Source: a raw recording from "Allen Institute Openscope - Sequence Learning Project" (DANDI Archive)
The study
Head-fixed mice passively watch three 2 s greyscale natural movie clips (A, B, C) while a multi-plane two-photon microscope images four visual cortical areas at two depths each. Random-order sessions come before and after training with the repeated sequence A-B-C. The collection was made to ask whether cortical neurons come to predict a learned sequence, and whether this is common to several areas.

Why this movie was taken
It is one of many recordings, not picked for its content; a random-order session with five earlier training sessions on record. Awake female mouse 703102 (148 days; Cux2-CreERT2;Camk2a-tTA;Ai93), primary visual cortex, one plane 155 µm deep, 3 min into the session. GCaMP6f in upper-layer excitatory neurons brightens when a cell fires. Left: fluorescence. Right: same field as dF/F against each pixel's median in this clip, 0% black to +52% white; flickering speckle is noise. 142 frames over 59.32 s (about 0.42 s apart, each averaging 4 raw frames), smoothed; 1.21 µm per pixel. Averaging blurs fast events, and steady brightness is absent on the right. Onsets (s): A -1.2, 4.8, 12.8, 24.8, 28.8, 42.8, 48.8, 52.8; B 14.8, 16.8, 26.8, 30.8, 56.8; C 0.8, 2.8, 10.8, 22.8, 36.8, 50.8, 54.8, 58.8; grey 6.8, 8.8, 18.8, 20.8, 32.8, 34.8, 38.8, 40.8, 44.8, 46.8. Mean running speed is 0 throughout.

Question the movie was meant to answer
Which cells, if any, change in brightness, when, and is there any consistent relation to clip A, B, C or grey?

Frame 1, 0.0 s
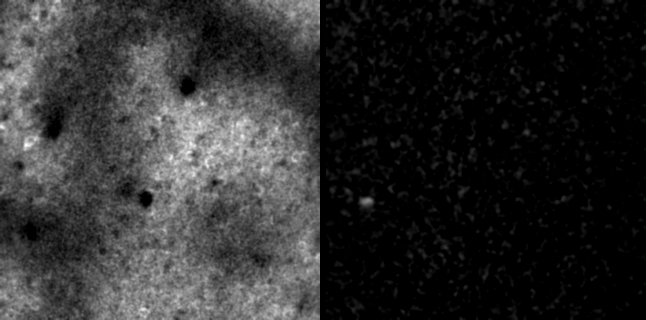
This is layer 2/3 of primary visual cortex in an awake, stationary mouse, where excitatory pyramidal neurons receive visual input from layer 4, feedback from higher areas and local inhibition. When a neuron spikes, calcium enters through voltage-gated channels and binds GCaMP6f, which brightens quickly and fades over several hundred milliseconds. The raw fluorescence comes from labelled somata packed in a haze of dendrites and axons. The round dark holes are probably blood vessels seen in cross-section, and the broad dim bands are probably shadows of vessels at the surface.

Upper-layer cells in mouse V1 are known to fire sparsely, each to particular features of a scene. The experiment asks whether these cells respond consistently to clips A, B, C or grey. With the clips now in random order, it can also serve as a comparison for effects of the earlier training, though one minute cannot test prediction.

The network is mostly quiet 1.2 s into clip A. One soma-sized spot, near a vessel, stands clearly above its own median, so that neuron has probably fired recently. The close-up region holds only weak speckle, with no convincing active cell. One event cannot separate a response to A from spontaneous firing; later A presentations will test it.

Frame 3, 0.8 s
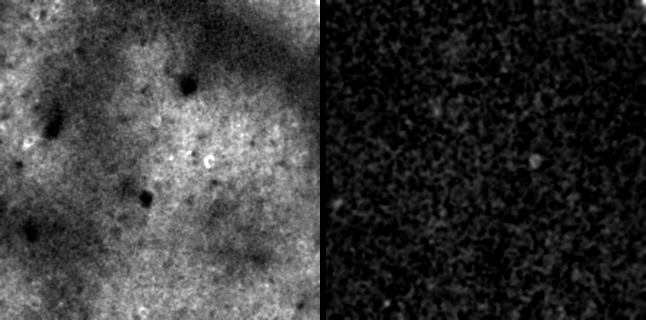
A second neuron becomes active late in clip A, within the brightest patch of tissue. It is undetectable at 0.0 s, clear by 0.4 s, and still raised at 0.8 s with a broader, rounder signal. In the raw fluorescence it forms a ring around a dark centre, as expected for GCaMP6f filling the cytosol but not the nucleus, so this is a soma. It probably fired a short burst, with calcium staying high over both frames. Because it brightened about 1.6 s into A, before C began at 0.8 s, C cannot have triggered it. A late feature of A could have, or spontaneous firing.

The earlier spot near the vessel has almost gone by 0.4 s. GCaMP6f decays fast enough for that, so a brief burst just before the recording began remains the best reading.

Fluorescence also rises by about 3% across the whole tissue at 0.8 s, roughly in proportion to local brightness and with no sideways shift above about 0.25 µm. Neuropil activity is therefore likelier than noise or lateral movement, though a slight focus change is not excluded.

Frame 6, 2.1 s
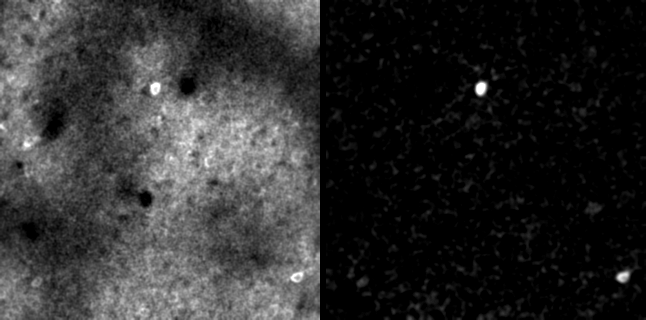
Different neurons fire in turn as clip C plays. About 0.5 s after C began, a soma to the right of the brightest tissue jumps from undetectable to strongly bright. It holds through 1.7 s and is nearly back to its median by 2.1 s, consistent with a brief burst followed by calcium clearance and GCaMP6f decay. As it fades, two others switch on about 1.3 s into C: one beside a vessel, which saturates the dF/F scale, and a dimmer one near the lower right edge. Both appear as rings in the raw fluorescence, so these are somata.

The late-A neuron has gone quiet. Such a relay could arise if each cell prefers a different feature of the changing scene, but spontaneous firing is not excluded. C repeats at 2.8 s, so stimulus-locked cells should return near 3.3 and 4.1 s.

The field-wide rise also persisted at 1.3 s before fading, making single-frame noise less likely; neuropil activity or movement remain possible.

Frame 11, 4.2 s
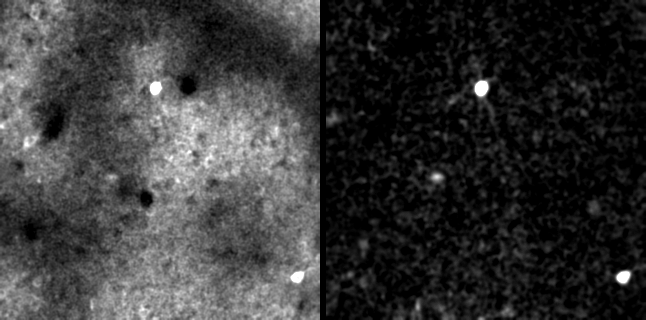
Three neurons repeat their order and timing on the second showing of C, pointing to responses locked to particular moments of the movie. The soma to the right of the brightest tissue fires again by 3.4 s, about 0.6 s into C, and is fading by 3.8 s. The cell beside the vessel and the one near the lower right edge, both back to baseline by 2.9-3.4 s, return abruptly at 4.2 s, 1.4 s into C and at least as strongly as before. Chance firing is now a weaker explanation, although two back-to-back showings cannot exclude a 2 s rhythm. C at 10.8 s, after grey, will test this near 11.4 and 12.2 s.

The vessel cell's faint radiating threads are probably proximal dendrites, where back-propagating spikes could admit calcium.

Other cells fire around the join between the two showings: a right-edge soma at 2.5-2.9 s and a lower-middle soma at 2.9-3.4 s, about 1.7-2.5 s after the first C began. A response to the end of C is possible, as is one to its restart; the end of this showing, near 4.8 s, can separate them. A dimmer spot near the central vessel at 4.2 s had no counterpart in the first C.

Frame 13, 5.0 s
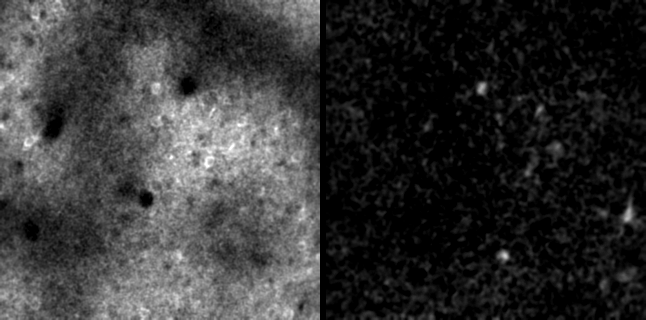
The late-C responses end as clip A takes over at 4.8 s, while a third C-linked cell takes its turn. The cell near the lower right edge is fading by 4.6 s, and an elongated signal about 12 µm away, probably a neighbouring cell or process, is brighter in that frame; both are almost gone by 5.0 s. The neuron beside the vessel still saturates at 4.6 s and is only weakly raised at 5.0 s. It probably fired longer or loaded more calcium, so pumps and GCaMP6f unbinding took longer to bring it down.

The lower-middle soma seen at 2.9 s fires again at 4.6-5.0 s, 1.8-2.2 s after C began. This time A follows rather than another C, so a response to the end of C fits better than one to the next clip's start; C at 10.8 s should bring it back near 12.8 s.

Near the right edge, a wedge-shaped cell with a tapering, probably dendritic process appears only at 5.0 s, about 0.2 s into A. An onset response is possible, as is late-C or spontaneous firing. The dim spot by the central vessel lasted one frame.

If the late-A neuron is stimulus-locked, it should return near 6.4 s.

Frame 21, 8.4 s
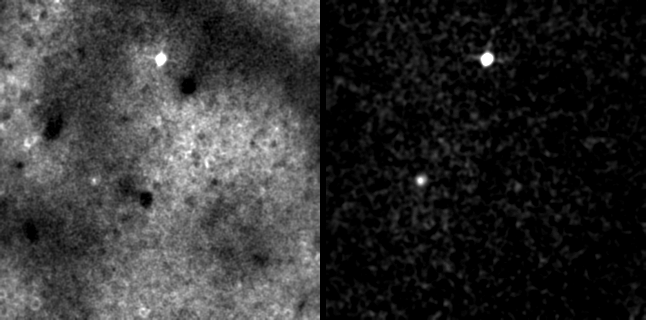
Most neurons fall quiet as A gives way to grey, then two fire strongly with no moving image to drive them. The vessel cell is gone and the wedge-shaped cell nearly gone by 5.5 s, when a dimmer spot near the lower right edge appears briefly. The late-A neuron shows no response at 6.3 or 6.7 s, so its earlier burst was probably spontaneous, or its response to A is unreliable. Tissue fluorescence falls by about 4-5% late in A, perhaps lower neuropil activity. A small spot toward the right edge rises at 6.7 s and fades by 7.2 s.

At 7.6-8.0 s, 0.8-1.2 s into grey, a thin winding process near the upper left corner brightens with no soma in view, probably calcium in a dendrite or axon of an out-of-plane cell. A soma 37 µm above the vessel cell, and distinct from it, is faint in the same frames. At 8.4 s it saturates, with faint flanking processes that are probably dendrites, and a smaller left-centre cell lights up. Such a delay argues against a simple response to grey onset; a slower release from clip-driven suppression, recurrent activity or a change in arousal could each explain it. The grey starting at 18.8 s can test for repetition.

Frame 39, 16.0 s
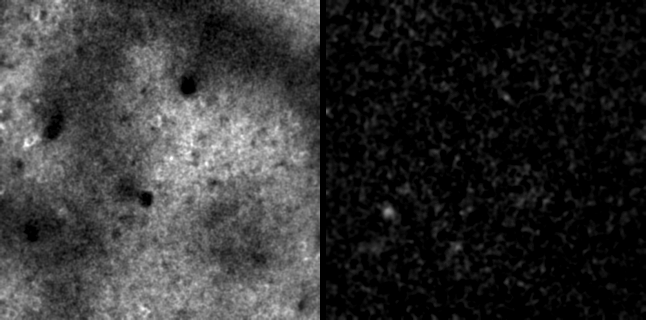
The neuron beside the vessel passes its test: it fires again at 12.2 s, 1.4 s into C, and saturates as before. This showing followed grey, so a 2 s rhythm no longer explains its timing, and a response to a particular moment of C is now the best reading. The lower-middle soma also returns at 13.0 s, 2.2 s after C began. The partner near the lower right edge and the early-C cell both stay silent (11.4 s for the latter), so they are less reliable.

The soma above the vessel cell stays saturated through grey to 10.5 s and is fading at 10.9 s, just after C starts. GCaMP6f decay alone is too fast for such a plateau, so it kept firing. A lower soma joins it from 9.3 to 10.5 s, and the left-centre cell fires again at 10.5 s.

A now recruits cells at its start: a left-edge soma and a lower-right one at 13.0 s, 0.2 s in, and another lower-right soma at 13.0-13.5 s. The late-A neuron is silent. Tissue fluorescence falls by up to 5%, as in the previous A, which favours lower neuropil activity over chance movement.

In B, a left-edge soma fires at 15.1 s, 0.3 s in, and a left-side soma at 15.6-16.0 s. The B starting at 16.8 s tests both.

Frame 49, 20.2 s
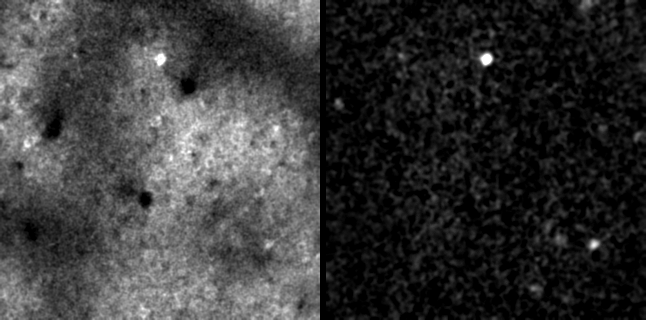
B drives the same left-side neurons twice in a row, and grey then brings back the neuron that fired in the first grey. In late B, at 16.4 s, a soma right of the upper vessel and one at lower left are active. A left-edge soma fires at 16.8 s and is fading at 17.2 s. It also fired at the start of the previous B, and since each frame averages about 0.4 s, an early response to this B is possible. The left-side soma of 15.6-16.0 s returns at 17.7-18.1 s, 0.9-1.3 s into B: matching phase on two showings supports B-locking. The lower-left late-B soma returns at 18.5 s, 1.7 s in, but the one right of the upper vessel does not. Another lower-left soma fires at 17.2 s, with no counterpart in the first B.

The field is nearly silent at 18.9 and 19.4 s. At 19.8 s, 1.0 s into grey, the soma above the vessel cell saturates, the same cell as at 8.4-10.5 s, with a left-edge soma; at 20.2 s a lower-right soma joins. The left-centre cell does not return. The neuropil also brightens broadly. A grey preference or internally generated activity that clips suppress would both explain the repeat.

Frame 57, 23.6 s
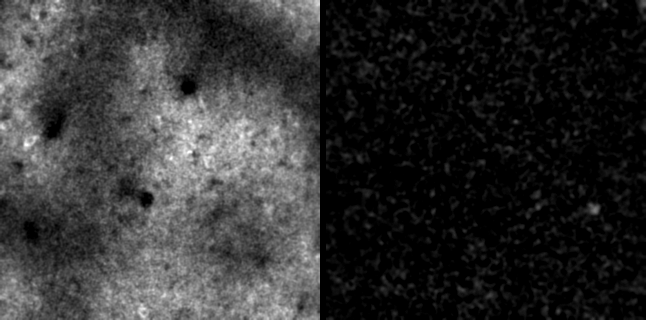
The grey-active firing continues through the second grey, with different cells joining and leaving before it stops near the return of C. The soma above the vessel cell stays bright to 21.5 s, dips at 21.9 s, rebounds at 22.3 s and is already falling at 22.7 s, so it probably fired repeated bursts over about three seconds. The lower-right soma is fading by 21.0 s, when a neighbour is active, and a right-edge soma saturates at 21.5 s, dips at 21.9 s and is strong again at 22.3-22.7 s. The common dip suggests shared recurrent or arousal-related input; the tissue keeps its brightness and sharpness at 21.9 s, so axial movement is an unlikely cause. The lower soma of the first grey also returns at 22.3 s, so grey recalls several of the same cells.

C begins at 22.8 s, and by 23.1 s the two brightest cells are nearly silent. Inhibition recruited by the clip could end their firing, but the first had begun to fall beforehand.

The early-C neuron does respond, weakly, at 23.1-23.6 s, 0.3-0.8 s into C, which keeps it as a C responder with variable gain. The vessel cell's test comes near 24.2 s.

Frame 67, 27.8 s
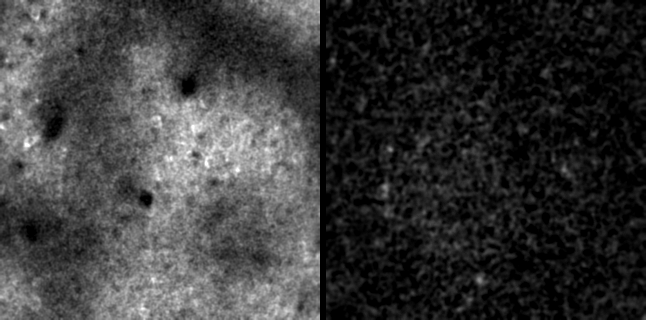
The neuron beside the upper vessel answers C for the fourth time: silent at 23.6 s, it is bright at 24.0 s, 1.2 s into the clip, saturates at 24.4 s and is smaller by 24.8 s. Its partner near the lower right edge returns too (three of four showings).

A separate group fires at the end of C. The lower-middle soma and one to the left of the vessel cell light up at 24.8 s, just as A begins and too soon for A to have driven them; both were also active near the end of each earlier C, making them end-of-C responders. A right-edge cell joins them, but it lies about 85 µm from the wedge-shaped cell of 5.0 s and is a different neuron.

A then recruits lower-right somata at 25.2-25.7 s, 0.4-0.9 s in, one of them the cell active at 13.0-13.5 s, so early-A responses gain support. A lower-left soma follows at 25.7 s. By 26.5 s the field is quiet and tissue fluorescence has fallen nearly 5%, as in earlier showings of A. The late-A neuron is silent.

The left-edge soma returns at 26.9 s, again at the start of B. The left-side B soma is only weakly raised at 27.8 s, 1.0 s in.

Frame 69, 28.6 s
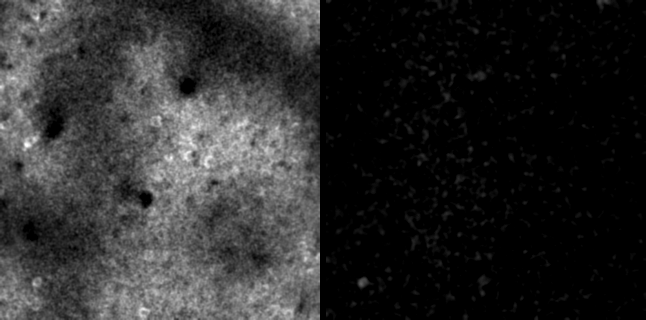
A few lower-field neurons fire briefly and out of step as B runs to its end. The lower-middle soma, moderate at 27.8 s, strengthens by 28.2 s (1.4 s into B), when a second soma above and to its left fires strongly and a weaker right-edge spot appears. The second soma was also weakly active about 1.2-1.3 s into both earlier B showings, so it is a candidate B responder. By 28.6 s only a dim trace of the first remains, so these were probably short bursts. A lower-left soma, barely raised at 28.2 s, is then clear and forms a ring in the raw fluorescence. It fired at 17.2 s at a different phase of B, which argues against tight locking. The staggering could reflect preferences for different late-B features, or sparse spontaneous firing. The B starting at 30.8 s can test it near 32.2 and 32.6 s.

The left-side B soma has stopped by 28.2 s, the same phase at which its earlier responses ended, so B drove it weakly this time rather than not at all.

Background falls by about 3% across the field at 28.6 s. Lower neuropil activity is the simplest reading, since the tissue is not visibly sharper.

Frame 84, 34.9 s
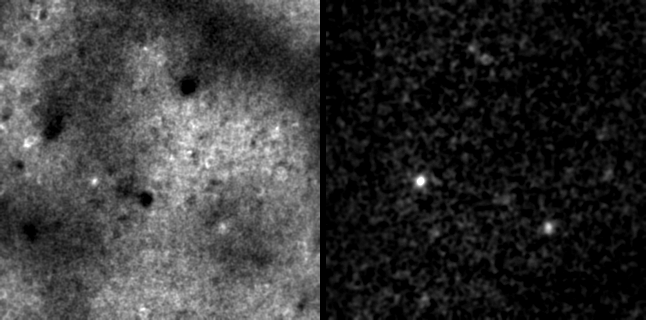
Each clip again calls up its own cells, and grey recalls others. A lower-right soma fires at 29.0 s, 0.2 s into A, as at 13.0 s; another at the lower-right border saturates by 29.4 s and is silent at 30.7 s. The late-A neuron then fires in the same place and phase as in the first A, so its response is unreliable rather than absent.

The left-edge soma fires 0.3 s into B at 31.1 s, its fourth B in four. The left-side B soma is strong at 31.6-32.0 s, also its fourth, and a lower-central soma joins it. At 32.4 s, 1.6 s in, somata right of the upper vessel and at the lower border saturate; the first also fired at 16.4 s. The lower-left cell of 28.6 s does not return clearly, but B-locking is well supported in the others.

At 33.7-34.1 s, 0.9-1.3 s into grey, the winding upper-left process brightens without a visible soma, at nearly the same lag as in the first grey. A lower soma fires at 34.5 s and the left-centre cell at 34.9 s, both first-grey cells, while the soma above the vessel cell is only faint. Grey thus recalls a recurring set with variable lag and membership.

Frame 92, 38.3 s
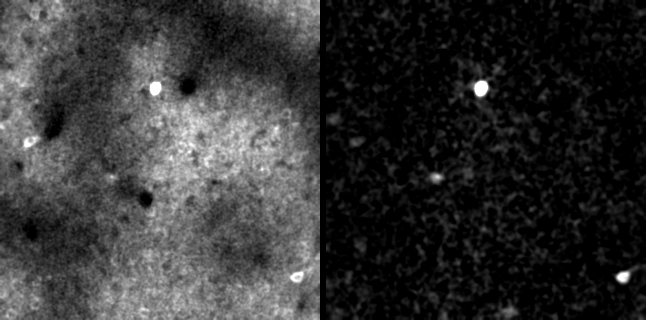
The neuron beside the upper vessel answers C for the fifth time in five showings. It is undetectable at 37.9 s and saturates at 38.3 s, 1.5 s into the clip, again after grey, so its lock to a late-C moment looks robust within this minute. Its partner near the lower right edge returns in the same frame (four of five), as a ring with a thin, probably dendritic, process. Shared input driven by one feature could explain the pairing, as could a synaptic connection. The spot by the central vessel also returns; it last fired at this phase of C at 4.2 s, and it is not the left-centre grey cell of 34.9 s.

The early-C neuron fires strongly at 37.4 s, 0.6 s into C, restoring its claim: it has now responded on four of five showings, once weakly, and not outside C.

Before C, grey holds further firing. The two earlier somata fade, and a right-side soma with a neighbour below it lights up at 35.3 s, joined by an upper soma at 35.8 s. The right-side soma dips at 36.6 s and saturates again at 37.0 s, suggesting repeated bursts. It began before C and is nearly silent by 37.9 s, so grey-period firing again ends once C is playing, perhaps through recruited inhibition.

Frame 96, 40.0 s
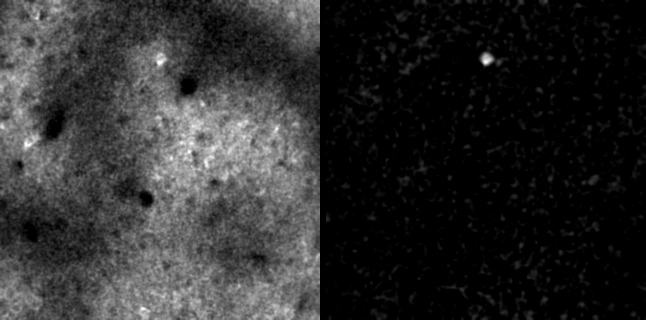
The C responses die away as grey begins at 38.8 s, and a grey-active neuron then fires on the unchanging screen. The cell beside the upper vessel is still bright at 38.7 s, faint at 39.1 s and at baseline by 39.5 s, as expected once firing stops and GCaMP6f releases its calcium. Its partner near the lower right edge has gone by 38.7 s, so its burst was probably shorter or weaker.

The lower-middle soma returns at 38.7 s, 1.9 s into C and too early to be a response to grey, and lasts to 39.1 s. It has now fired at the end of all five C showings, whether C, A or grey came next, so it follows late C rather than the next stimulus, although it also fires earlier in C at times. The soma left of the vessel cell and the right-edge cell of 24.8 s join it.

After near silence, the soma above the vessel cell lights up at 40.0 s, 1.2 s into grey. It is the cell that fired 1.6 and 1.0 s into the greys beginning at 6.8 and 18.8 s, so a delayed preference for the blank screen is now as plausible as spontaneous activity, although its weak showing after 32.8 s argues against a fixed response.

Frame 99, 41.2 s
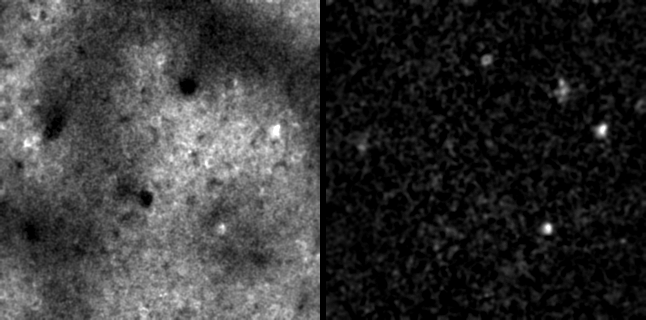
Firing passes from cell to cell during grey, and the cells are those of earlier greys. The soma above the vessel cell stays bright to 40.4 s, then drops to a faint ring by 41.2 s, so its burst has probably ended and its calcium is clearing. A lower-right soma, the one active at 9.7, 22.3 and 34.5 s, is faint at 40.4 s, saturates at 40.8 s and remains bright at 41.2 s, overlapping the first cell's decline. At 41.2 s the right-side soma of 35.3-37.0 s appears, alongside a diffuse, lobed patch right of the upper vessel, perhaps the dendrites of an out-of-plane cell.

The right-side soma came on 2.5 s after the grey of 32.8 s and 2.4 s after this one, so a slow response to the blank screen is possible; the right-edge cell of 21.5 s lies about 50 µm away and is a different neuron. Recurrent activity recruiting the same cells a few at a time would also fit. The lower-right soma's lag varies from 1.6 to 3.5 s after grey begins, which is harder to square with a fixed response. The grey run starting at 44.8 s tests the right-side soma near 47.3 s.

The faint field-wide rise at 41.2 s could be neuropil activity or a small focus change.

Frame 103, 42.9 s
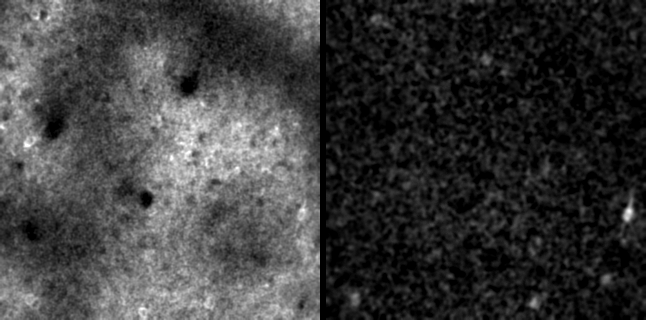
Firing keeps passing between neurons through the end of grey, in brief, staggered bursts. The right-side soma is already faint by 41.7 s, while the lower-right one stays bright until then and fades over the next two frames. A left-edge soma fires only at 42.1 s, and at 42.5 s the soma above the vessel cell fires again, beside a new saturating soma near the right border. These different delays on an unchanging screen fit recurrent activity among grey-active cells better than one shared offset response.

By 42.9 s, 0.1 s into A, those cells are nearly quiet and others begin. A wedge-shaped neuron lights up near the right edge with a tapering, probably dendritic, process, in the same place as the one seen as A began at 5.0 s. That time it followed C and now it follows grey, so an early response to A is the common factor, but four intervening A showings left it silent, so it is unreliable at best. The lower-right soma that fired as A began at 13.0 and 29.0 s is also raised, more consistent evidence for an A-onset response, with weaker somata along the lower border. A at 48.8 s can test both. Tissue is about 4% brighter and rings slightly crisper, so a small focus shift may add to the changes.

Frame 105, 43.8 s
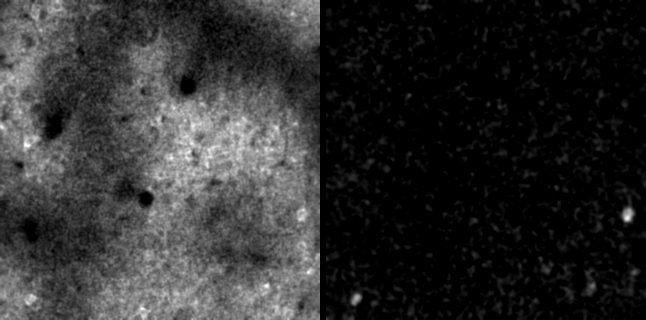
Early in A, a group of neurons fires together briefly, supporting onset responses to A, though with changing membership. By 43.3 s, 0.5 s into the clip, the wedge-shaped right-edge cell and a lower-left soma, both already raised at 42.9 s, have strengthened to saturation. A lower-middle soma and a lower-right soma with a long, probably dendritic, process appear in the same frame. By 43.8 s the latter two are at or near baseline, while the first two remain raised but dimmer, probably after longer firing or greater calcium load.

The lower-right cell with the process sits where an elongated signal appeared at the end of C at 4.6 s, not where cells fired early in A at 5.5 and 29.4 s, so it has no established link to A. A better candidate is a dimmer lower-right soma raised at 43.3 s, which also fired 0.2-0.9 s into the A showings at 12.8 and 24.8 s. A at 48.8 s tests the wedge-shaped cell and this soma near 49.3 s.

Background falls across the field at 43.8 s, as it has in each A so far. A stimulus-linked drop in neuropil activity explains that better than chance focus shifts.

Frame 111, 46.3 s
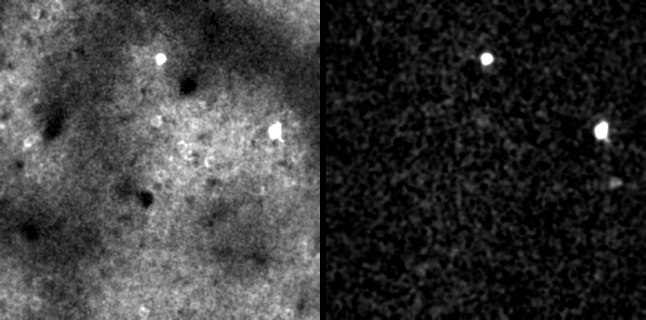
As A gives way to grey, the A-period firing dies out, and two grey-active neurons then begin sustained firing within one frame of each other on an unchanging screen. The wedge-shaped right-edge cell fades through 44.6 s, while a neighbour to its left rises weakly at 44.2 s; both are gone by 45.0 s. The late-A neuron again shows no response.

At 45.4 s, 0.6 s into grey, the soma above the vessel cell saturates and the right-side soma of 35.3 and 41.2 s switches on. The right-side cell keeps growing to 46.3 s, when a short, probably dendritic, process shows. GCaMP6f would already be fading after one brief burst, so both probably kept firing. A weaker soma below joins by 45.9 s; it fired beside the right-side cell at 35.3-35.8 s as well.

The upper soma's strong firing has come in four of five grey runs and not during clips, so it clearly depends on the blank screen. Its lag varies from 0.6 to 1.6 s, even after the same clip, and the right-side cell's from 0.6 to 2.5 s. That favours internally generated activity released when clips stop over a fixed offset response. The field-wide rise of about 3% could be neuropil activity.

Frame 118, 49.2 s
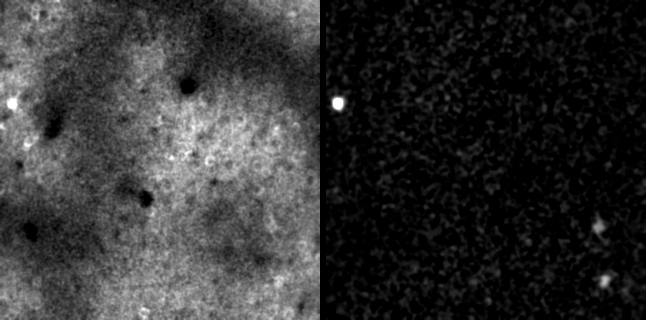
The grey-period firing winds down by itself before A returns at 48.8 s, so inhibition recruited by the clip cannot have ended it this time. The right-side soma shrinks from 46.7 s and is nearly gone by 48.0 s. The soma above the vessel cell stays saturated to 47.5 s, dims by 48.4 s and is almost undetectable at 48.8 s. Its plateau of more than two seconds probably reflects repeated spiking, followed by calcium clearance.

The right-side soma is declining near 47.3 s rather than rising, so its lag after grey onset is not fixed. The right-edge cell that fired in grey at 21.5-22.7 s returns at 48.4-48.8 s, another member of the recurring grey set, and is gone by 49.2 s.

At 49.2 s, 0.4 s into A, a left-edge soma saturates after being clearly raised at 48.8 s. It also fired as A began at 12.8 s but once in grey at 19.8 s, so its link to A is uncertain. Two lower-right somata switch on at 49.2 s, and both are cells active early in previous A showings, one from about 0.2 s and one near 0.5 s after onset. Their repetition makes early-A responses convincing. The wedge-shaped cell shows no response, so its link to A is weak.

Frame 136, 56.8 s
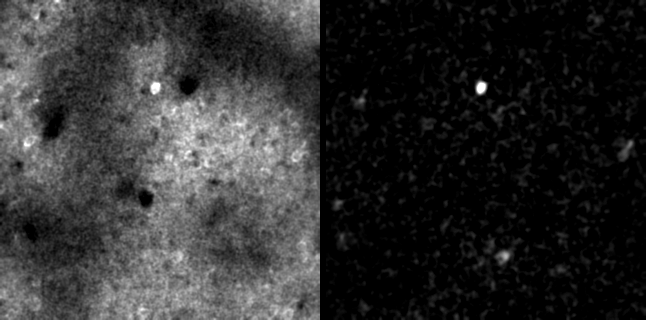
The neuron beside the upper vessel answers C on its sixth and seventh showings, as part of a cast that follows the clip in order. The early-C soma comes first, modestly at 51.3 s and more clearly at 55.5 s, 0.5-0.7 s into C. The vessel neuron saturates at 52.2 s, 1.4 s into the clip, and, after a faint start at 56.0 s, at 56.4 s, 1.6 s in. Its lower-right partner rises in the same frames, now on six of seven showings. The right-edge cell and the lower-middle soma follow at 52.6-53.0 and 56.8 s, the lower-middle one only weakly the first time, whether A or B comes next. Different neurons therefore mark different moments of C, with gain that varies between showings.

A has its own order. A left-side group fires 1.3-1.7 s into A at 50.1-50.5 s and more weakly at 54.3 s. The two lower-right somata return at 53.0 and 53.4 s, 0.2-0.6 s into A, and a lower-left soma saturates at 53.9 s, 1.1 s in, as it did near this phase at 25.7 s. The late-A neuron is silent at 50.5 and 54.3 s. Shared visual features or synaptic coupling could link cells that fire together.

